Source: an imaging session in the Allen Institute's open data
# Registered but not reported: inhibitory neurons of visual cortex in a mouse that runs past its rewards

A mouse trained to lick whenever a picture changes failed to do so in time on 98 of 186 changes in this session. Its score suggests an animal that saw poorly or lost interest. The inhibitory neurons of its primary visual cortex suggest something else. Nine in ten of the misses came while the mouse was running, a state in which most of these neurons were far more active than usual. They still marked the missed changes, about as strongly as the reported ones and within 75 milliseconds. A tenth of a second later the mouse usually braked hard. The change had passed through the visual system and reached the legs, and the lick then came too late or never.

A slower process ran alongside. A quarter of the inhibitory cells became more active when a picture was left out. Over the hour this activity tripled, and the rest of the population shifted in the same direction.

## The cells and the task

Inhibitory neurons are a minority in the cortex, and they control when and how strongly the excitatory majority fires. Other work divides them into families. Parvalbumin (PV) cells deliver fast inhibition near the cell body. Somatostatin (SST) cells inhibit dendrites. VIP cells mainly inhibit other inhibitory cells, and neurogliaform cells, common just under the surface, spread a slow, diffuse inhibition. In this mouse, a 20-week-old male, inhibitory neurons of all families carried the calcium indicator jGCaMP8s. They were therefore seen side by side, but any family name given to a cell below is a guess.

A two-photon microscope followed 513 cells at eight depths from 40 to 305 µm, spanning roughly layers 1 to 3 of a patch 400 µm wide, about 9.5 times a second. Activity is given as ΔF/F, the percentage by which a cell's fluorescence exceeds its baseline.

The mouse was head-fixed on a disc and free to run. For an hour, one of eight natural pictures flashed for 250 ms every 750 ms, with grey in between. The picture repeated several times and then changed, and a lick within about three quarters of a second earned water. Licking too early postponed the change. On 161 occasions a flash was omitted. By the protocol, this session introduces a new set of pictures to a mouse trained on another set. Five minutes of grey screen came before and after the task, and a short film ended the session.

## Running lifts most of these cells for minutes at a time

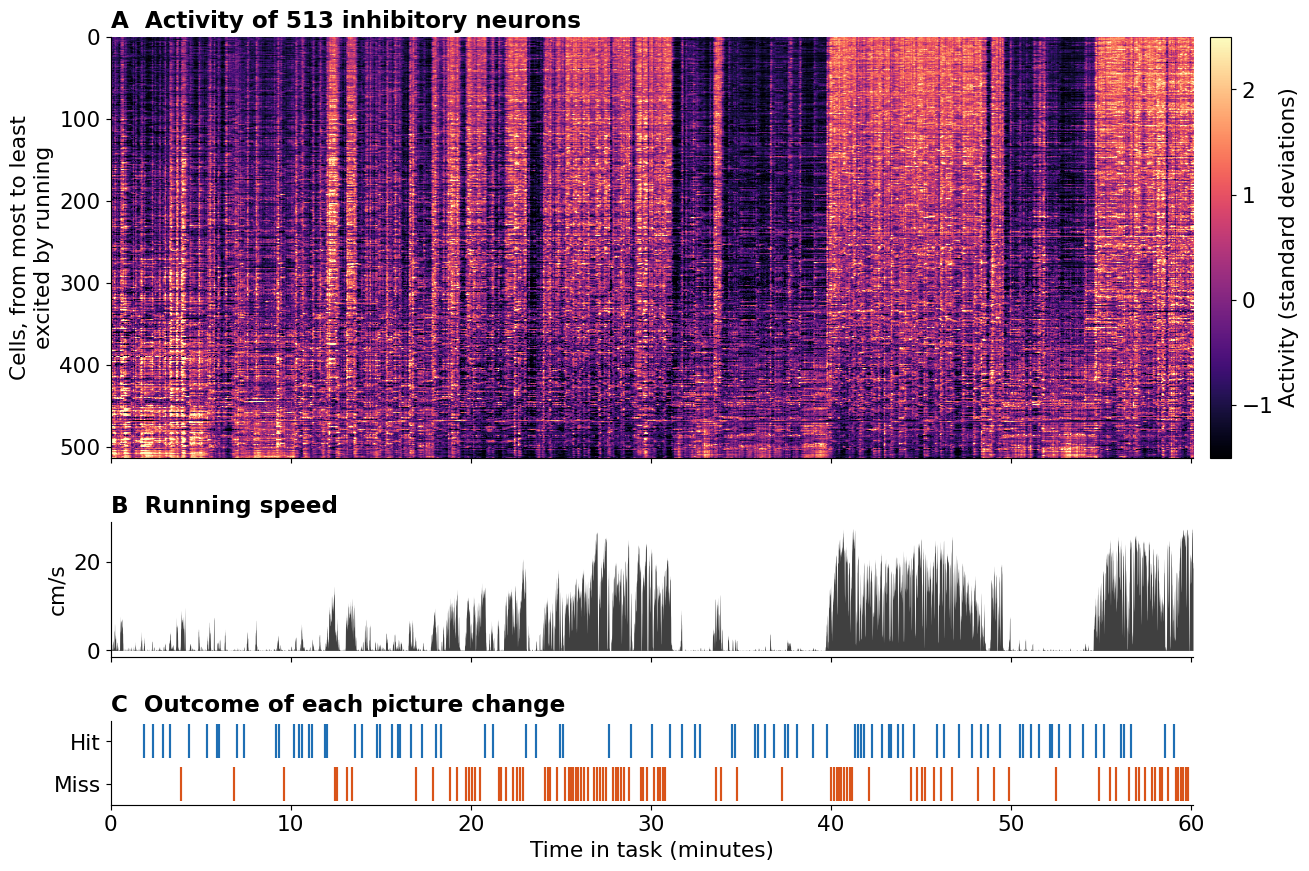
The population switched between two levels of activity, each lasting up to many minutes, and the switches followed the legs (panels A and B). The mouse was running, faster than 5 cm/s, for 39% of the task and standing for 48%. Mean activity was 18% ΔF/F during standing and 53% during running. A repeated picture, by comparison, added about 8 points. Calcium piles up during sustained firing, however, and allowing for this, the lift from running was roughly one to two times the brief peak caused by a picture.

Activity rose with speed in 72% of cells and fell in 8%. Largely the same cells followed running on the final grey screen and during the film, so the effect does not need the task. Nor is it just a glow from the surrounding mesh of fibres, the neuropil: 78% of cells were still brighter during running with that signal wholly removed.

Performance switched too (panel C). Standing, the mouse reported 48 of 56 changes, or 86%. Running, it reported 32 of 120, or 27%. Its false licks to repeated pictures also fell, from 26% to 7%, so the running mouse was less ready to lick at anything, and it postponed fewer changes. Satiety is a poor explanation, because in the last half hour the standing mouse still caught 21 of 25 changes. The running mouse even improved, from 9 of 60 in the first forty minutes to 23 of 60 in the last twenty.

Locomotion is known to excite VIP, SST and PV cells alike during visual stimulation (Pakan et al., 2016, eLife). How an inhibitory subtype responds to brain state also tracks the acetylcholine receptors it expresses (Bugeon et al., 2022, Nature). Acetylcholine released during arousal, together with stronger local excitation, is thus a likely cause of the lift. This session cannot separate movement from the arousal that goes with it.

## The cells register the changes that the mouse misses

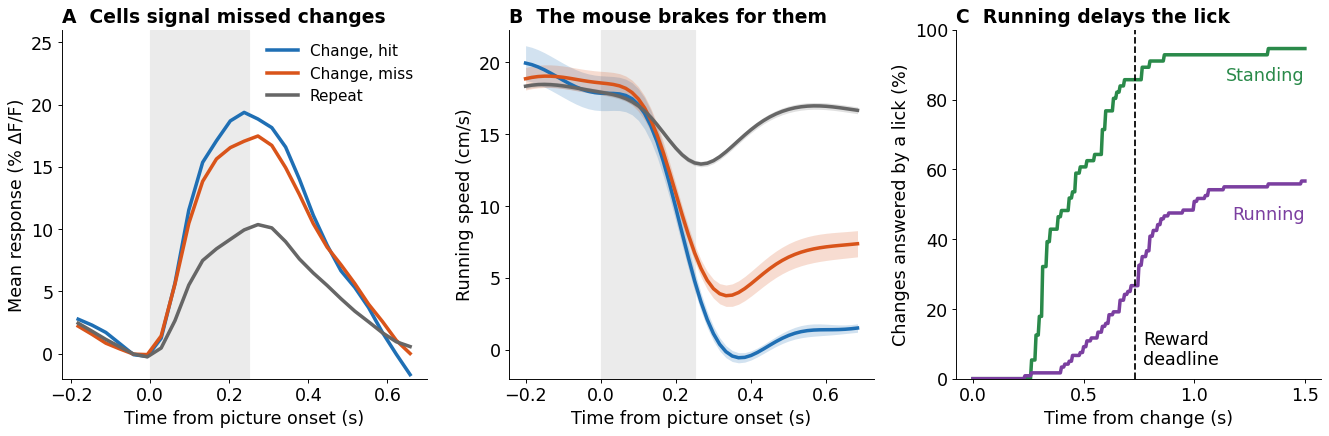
One might expect so much active inhibition to smother the visual signal and cause the misses. It did not smother the signal in these cells (panel A). During running, the average cell rose by 8.9% ΔF/F for a repeat, 17.5% for a reported change and 16.2% for a missed one. The last two were statistically indistinguishable. The population pattern, read on trials held out from training, flagged 78 of the 88 running misses as changes, along with 29 of the 32 running hits and only 2% of all repeats. It also identified the new picture on 85 of those 88 misses.

The legs reacted too, perhaps by reflex (panel B). Even repeats made the running mouse slow briefly. On missed changes, speed collapsed on average from 19 to 5 cm/s. It at least halved on 76% of the misses met in full stride, against 20% of repeats. The cells distinguished change from repeat 50 to 75 ms after the picture appeared, and the wheel did so at about 160 ms. The neural signal is therefore no echo of braking, and repeats on which the mouse happened to brake drew no extra response.

Often the lick was the weak link (panel C). When the mouse licked within 1.5 s of a change, its median delay was 0.40 s from standing and 0.75 s from running, right at the deadline. Of the 88 running misses, 36 were simply late licks. The probable reason is that this mouse stopped before it licked, and stopping used up the time allowed. On the other 52, with no lick even by 1.5 s, the cells still flagged about three quarters of the changes, but speed halved only a little over half the time.

Two results limit this reading. First, the contrast between new and old was blunter during running. A change evoked 3.1 times the response to the preceding flash during standing but only 1.8 times during running, so a downstream circuit had a smaller step to detect. Second, the misses with no lick had weaker responses than the changes that drew a lick, 14% against 18%. That gap came from which picture was shown, and it vanished when each picture was compared with itself. Across the eight pictures, those that drove the cells most tended to make the mouse brake hardest (correlation about 0.75), although one that drove them nearly as well as the average drew no lick on any of 14 running changes. The picture thus accounts for some failures, while the trial-to-trial size of the inhibitory response to a given picture accounts for few.

## The change signal is strongest near the surface, and a pause mimics only part of it

Almost all the cells responded to repeated flashes: 93%, or about 80% with the neuropil signal wholly removed. In 73% a change drew a larger response, and in only 5% a smaller one. Overall, a change evoked 2.1 times the response to a repeat. This ratio depended on depth. It was about 2.5 in the three planes from 40 to 116 µm and fell steadily to 1.65 at 305 µm. Deep cells reported each flash more evenly, and superficial cells gave more weight to what was new.

After one omitted flash, the same picture evoked 13.7% ΔF/F, between the usual 8.2% and the 17.4% evoked by a change. Much of that gain is only apparent, because an ordinary repeat rises against the fading calcium of the flash before it. Allowing for this, the rest won back roughly a fifth of the extra response to a change, about a third during standing and little during running. The cells that gained most from the rest tended to be those that gained most from a change (correlation about 0.5). The standing mouse was readily fooled. It licked at 33 of 44 such returning pictures, or 75%, more than twice its rate of false licks at comparable moments.

Synapses that weaken with use and recover slowly with rest could produce this pattern. A new picture arrives through fresh synapses, and an old one after a pause arrives through partly recovered ones. A model built on such depression reproduces both neural responses and mouse errors in this task (Hu et al., 2021, PLoS Computational Biology). The depth gradient could arise if adaptation accumulates as signals climb from the input layer, although a changing mix of cell families would also explain it. The cells were not as easily fooled as the mouse, however. Their full pattern marked only 20% of the returning pictures as changes.

## Cells respond in a repeatable order that does not follow depth

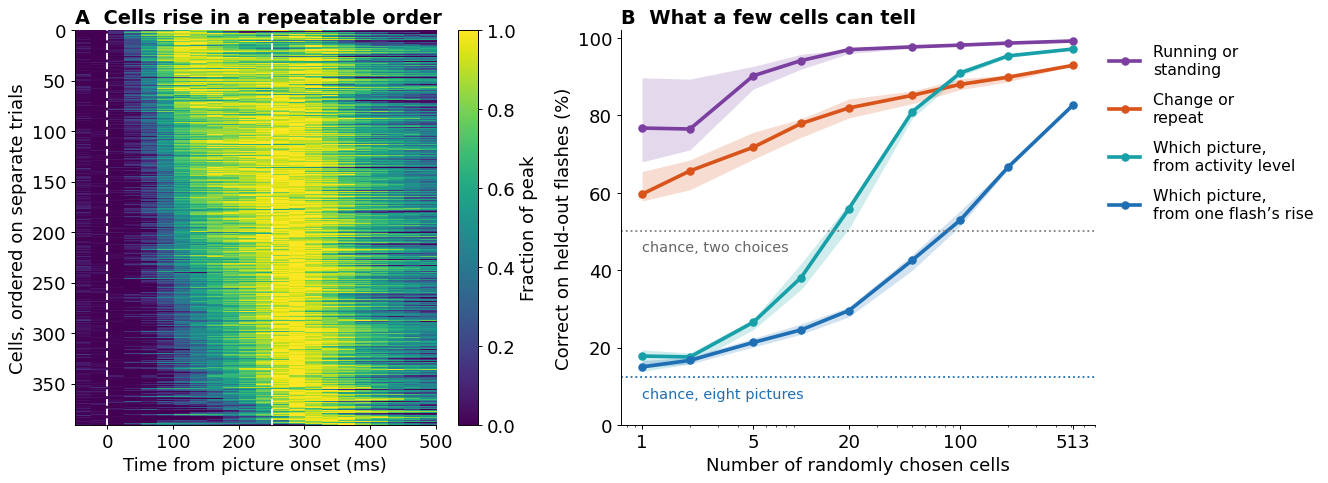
Among 391 cells with a clear response, the median cell reached half its peak 110 ms after picture onset (panel A). The fastest tenth did so by 67 ms, and the slowest tenth took 180 ms or more. The order was largely a property of the cells, with a correlation of 0.91 between separate halves of the trials and about 0.7 between pictures or between running and standing. Yet no wave travelled up or down the cortex. Fast and slow cells were mixed at every depth, and timing showed no trend with depth (correlation −0.02).

The two ends of the sequence differed in other ways. The earliest quarter had slightly larger cell bodies, 14.3 against 12.3 µm across, and their response grew 1.75-fold for a change, against 2.2-fold in the latest quarter. Inhibition thus seems to arrive first from cells that follow any flash, and later from cells that care more about a change. PV cells driven by feedforward input would fit the early group, and SST or VIP cells recruited by local activity would fit the late one. That is a guess, and cells that handle calcium at different speeds could add to the spread.

## Five cells give the state, twenty the change, hundreds the picture

The population carries its messages with very different redundancy (panel B). Five randomly chosen cells told running from standing with 90% accuracy. Twenty told a change from a repeat with 82% accuracy, and all 513 reached 93%. Chance is 50% for both.

Picture identity was spread more thinly. The typical responsive cell answered six of the eight pictures with more than half of its best response. Fifty cells named the picture on 81% of flashes from their level of activity, where chance is one in eight. That level leans heavily on calcium left by earlier flashes, however, and it usually named the wrong picture when the picture had just changed. From the rise caused by a single flash, fifty cells managed 43%, and it took the whole population to reach 83%. This single-flash code for repeated pictures was better during running than standing, 89% against 73%. The cells described the pictures best in the state in which the mouse scored worst.

Such broad tuning is expected if each inhibitory cell pools input from many differently tuned excitatory neighbours. Pooling preserves what the neighbours share, such as state and adaptation, and averages away much of what separates one picture from another.

## A ramp in the gaps triples within the hour

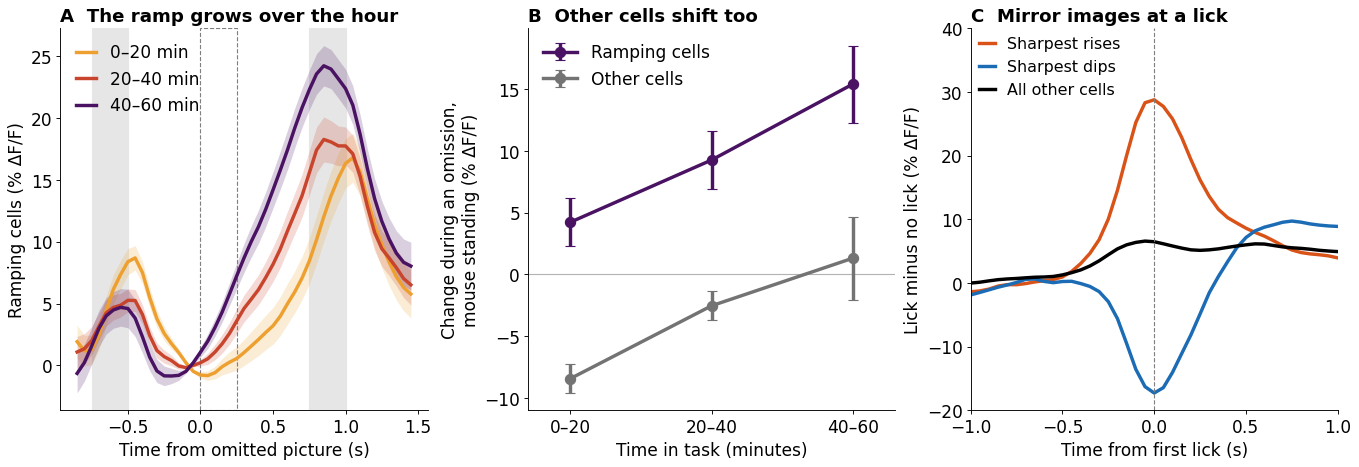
When a flash was omitted, 136 cells, or 27%, climbed steadily until the next picture arrived (panel A, where grey bars mark pictures and the dashed box the missing one). They made up 36% of the cells down to 116 µm and 20% of those deeper, with a peak of 44% at 80 µm. They were also closely tied to running, with a median correlation to speed of 0.57, against 0.30 for other cells.

The ramp was not fixed. It averaged 5.8% ΔF/F in the first twenty minutes, 11.2% in the second and 17.5% in the third. Meanwhile the same cells' response to repeated pictures shrank from 5.6% to 3.6%. The mouse ran more as time went on, but the ramp also grew during standing alone, from about 4% to 15%, the last figure resting on nine omissions. The cells had not simply become easier to see, since their lift from running stayed near 60 points throughout.

The shift was not confined to these cells (panel B). In the standing mouse, the other cells at first fell by 8 points during an omission and by the end no longer fell at all, a shift of 10 points against 11 in the ramping cells. Their response to repeats during standing also shrank, by about two fifths. During running they shifted about half as much as the ramping cells and kept their response to pictures. The growing ramp is thus the most visible part of a change across the population.

VIP cells are known to be driven by novel pictures, and to ramp between familiar ones and through omissions (Garrett et al., 2020, eLife). That comparison was made between separate sessions. The ramping cells here resemble VIP cells in their depth and their link to running, and they may have been caught partway from the novel mode to the familiar one. Novelty did seem to wear off quickly in the population as a whole. The first appearances of the seven pictures that followed the opening one evoked 25% ΔF/F, against 17% for later changes, and each exceeded its own later average.

Familiarity cannot be separated here from time spent in the task. Electrical recordings in this task also found omission activity growing through a session, yet ramps were steeper for novel pictures, and visual cortex showed no response timed to the missing one (Nitzan and Buzsáki, 2025, Science Advances). The ramp here need not express a prediction either. At running speeds, 76% of the ramping cells were more active on the long grey screen after the task than during the flashes, against 27% of other cells. On the grey screen before the task, fewer than half were. They may be cells that pictures come to hold down and grey releases, with a release that grows over the hour.

## Licking leaves a mark, but its sharpest features may be movement

When the standing mouse licked at an unchanged picture, 70% of cells were brighter than at matched moments without a lick, and 14% were dimmer (panel C). The common pattern was a rise of about 6 points of ΔF/F that began before the tongue touched the spout and lasted over a second. Arousal or a copy of the motor command could drive it.

About 3% of cells instead dipped sharply, by some 17 points, beginning a quarter of a second before contact and recovering about 0.4 s after it. Most lay at 245 µm or deeper, but they occurred as shallow as 40 µm. The deepest dips needed neither picture nor reward, since they also appeared in about 20 of 26 bouts of licking at a blank grey screen.

Another 8% of cells brightened with nearly the mirror-image time course, and a quarter of these lay in a strip along one edge of the image that held only 6% of the cells. A small shift of the brain as the mouse prepares to lick, carrying some cells into view and others out, could produce both patterns. Steadily active cells silenced by their inhibitory neighbours would also dip, but this session cannot establish such a pause.

## What this session adds

In this one mouse, the upper layers' inhibitory cells combined a large signal for running, a fast signal for change that stood out most near the surface, and a gap signal that grew within an hour. The change signal survived on most of the trials scored as failures, and so did a motor reaction to it. Only inhibitory cells were recorded and none were manipulated, so the session does not show what the excitatory output of the cortex carried, whether the cortex caused the braking, or what the mouse perceived. It does show that a missed lick was poor evidence that a change had gone unregistered.

